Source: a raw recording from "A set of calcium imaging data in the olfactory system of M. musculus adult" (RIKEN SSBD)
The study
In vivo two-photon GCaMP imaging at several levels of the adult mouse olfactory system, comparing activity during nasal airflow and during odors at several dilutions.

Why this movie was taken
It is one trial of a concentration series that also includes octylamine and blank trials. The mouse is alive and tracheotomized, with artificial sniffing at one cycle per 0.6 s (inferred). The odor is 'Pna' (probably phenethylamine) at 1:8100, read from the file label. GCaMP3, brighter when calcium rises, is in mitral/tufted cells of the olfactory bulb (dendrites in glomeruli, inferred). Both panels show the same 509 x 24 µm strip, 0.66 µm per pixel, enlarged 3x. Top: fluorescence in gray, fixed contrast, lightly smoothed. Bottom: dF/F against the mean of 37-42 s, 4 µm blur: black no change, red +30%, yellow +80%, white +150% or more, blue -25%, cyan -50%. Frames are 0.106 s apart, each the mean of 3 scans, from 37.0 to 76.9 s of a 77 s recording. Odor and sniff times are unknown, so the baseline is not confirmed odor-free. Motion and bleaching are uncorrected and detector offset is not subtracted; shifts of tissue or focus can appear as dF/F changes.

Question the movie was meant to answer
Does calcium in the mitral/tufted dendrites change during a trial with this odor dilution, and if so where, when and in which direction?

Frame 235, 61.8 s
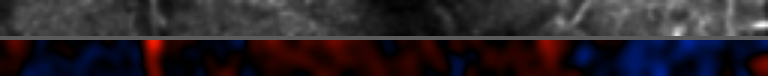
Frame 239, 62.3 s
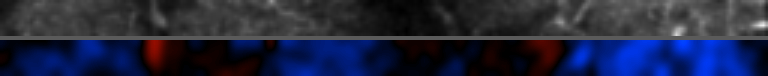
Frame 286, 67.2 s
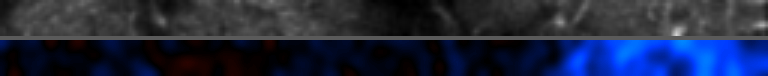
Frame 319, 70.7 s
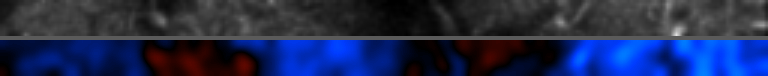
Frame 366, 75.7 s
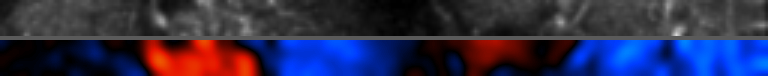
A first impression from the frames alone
After odor the strongest responder loses its airflow-driven calcium and sits at its still-air level while air still flows. Seen: after about 6 s of excitation the patch falls below baseline at 61.8 s, reaches 21-24% low by 63 s and its sniff swing shrinks from about 5% to 1%, while other patches still cycle at 0.60 s. It lifts partly by 70.0 s (about 17% low at best), then returns to about 24% low when the rhythm stops everywhere. The two low maps look alike: in the close-up the same diagonal band is deepest at 66.6 s and at 72.3-74.6 s. Earlier notes report the suppression in a 1:900 trial and not in a blank before 70 s. Inference: odor may temporarily disconnect this glomerulus from airflow drive, rather than pull it to a new, lower inhibited state. That would fit adapted or silenced sensory axons better than strong inhibition of the dendrites alone, but inhibition that removes the same calcium could look identical.

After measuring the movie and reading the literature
After odor, one glomerulus falls to still-air level
In both phenethylamine trials of one mouse, one patch of mouse smell-relay dendrites fell after the odor to almost the same low calcium signal it shows when nasal airflow stops, and nearly lost its sniff rhythm, while neighbouring patches still followed every sniff.

The test that would settle the cause, recording the sensory axons or their glutamate, cannot be made with these files. What can be counted is the dendritic state, in one patch of one mouse.

Dendrites here carry a standing calcium signal that depends on nasal airflow: when the sniff rhythm stops near 70.4 s the patch falls 27% in the blank and about 23% in PNA 1:8100. In 2 of 2 PNA trials it reaches that level about 8 s earlier, just after a strong excitation, while air still drives its neighbours. Nine of nine blocks at 1:8100 and eight of nine at 1:900 meet the criterion; none of nine does in the blank or either octylamine trial. Mean fluorescence agrees with still air within about 2%, the maps correlate at 0.98 and 0.97 with disjoint baselines, and also match the blank trial's still-air map at 0.92 and 0.85. The sniff swing falls to 6-17% and partly returns. Averaging three scans leaves about 5.6 frames per sniff, and the same processing shows sniffing in neighbours, so it did not create the loss. Display clipping is negligible. The excerpt ends at 76.9 s and starts at 37 s, so full recovery is not seen. A small axial shift is not wholly excluded, because the oblique process loses some contrast.

Loss of airflow-linked input would explain this. Several measurements limit that reading. An indicator floor would make strong inhibition look identical. Only 1 of 18 and 1 of 17 other strongly excited blocks, both or each adjoining the patch, reach the floor. In octylamine trials G1 loses most of its rhythm without having been excited, and G5 loses its rhythm with the mean down only 15%; rhythm loss therefore has other routes. At 66.4 s the level is slightly below still air, and rhythm appears to return before the mean, although the residual rhythm partly follows a neighbour and may be stray light. The patch also dips about 15% in the blank during the valve period, unexplained, but recovers when the PNA trials fall.

The nearest paper opened, PMC8059884, links suppressed mitral/tufted calcium to reduced glutamate and lists sensory adaptation among causes; PMC13116878 shows that resting glomerular calcium depends on airflow; PMC8474650 favours bulbar processing for suppressed outputs. I found no printed comparison with a glomerulus's own no-airflow state, but the likely source paper could not be read. 

In sum: a real and repeated floor in one patch; the step to 'disconnected from airflow' is untested.

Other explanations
1. Strong postsynaptic or feedforward inhibition, calcium clamped at the indicator floor (35%). For: same level and map expected; this patch and G1 lose their rhythm without excitation in octylamine trials; the patch dips about 15% in the blank at 55-62 s. Against: only the PNA trials end at the no-input level, with no clear deeper state.
2. Residual PNA, receptor block or lateral suppression during slow clearance (10%). For: odor clearance unknown. Against: G3 dips to about -13 to -16% only, keeps its swing and recovers within about 4 s.
3. Focus, motion, bleaching, display or averaging (3%). Against: local, map-specific, 2 of 2, G5 fine contrast not reduced, neighbours unaffected. For: the oblique process loses some contrast.
4. Valve-related airflow change (2%). The blank shows a valve-period dip, but recovers at 62 s, when the PNA trials fall.

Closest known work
Nearest: PMC8059884 (opened). Suppressed mitral/tufted calcium nearly always comes with reduced glutamate, and sensory adaptation, receptor-level inhibition or loss of tufted-cell drive are offered as causes. Same idea; what is left as new is the comparison of a post-odor state with the same glomerulus's own no-airflow state.
PMC13116878 (opened): plugging the nostril lowers basal glomerular calcium. Same airflow-dependent baseline; no post-odor comparison in passages read.
PMC4585128 (opened): habituation mainly peripheral; tests later odor responses.
PMC8474650 (opened): suppressed or off-then-suppressed outputs not seen in input, favouring the bulb; speaks for rival 1.
PMC6597857 (opened): GCaMP shows suppression only when ongoing activity is high; supports the floor caveat.
PMC4672005, PMC11908152, PMC3610170 (opened): no match in passages read.
PMC6474342 and PMC3761593: not in the open collection.

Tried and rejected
Shared-denominator artefact: rejected by disjoint baselines, partialling F0, rolled nulls and the independent blank map.
Duplicates, saturation, in-plane motion: rejected. Blur of G5: not supported.
Early airflow stop: rejected, G1-G3 stay sniff-locked.
Map match as proof of mechanism: rejected. The blank's partial dip matches its own still-air map at 0.80 and 1:2700 at 0.72, so part of the pattern is where calcium-dependent light lies.
Strong excitation as sufficient cause: rejected (1 of 18 and 1 of 17 other excited blocks).
Loss of swing as specific to prior excitation: rejected (octylamine G1, G5).
Swing-mean dissociation as proof against disconnection: not relied on, possible bleed-through.
The 1.18 fraction in a check used baselines at different drift stages; common baselines give 0.84-1.08.

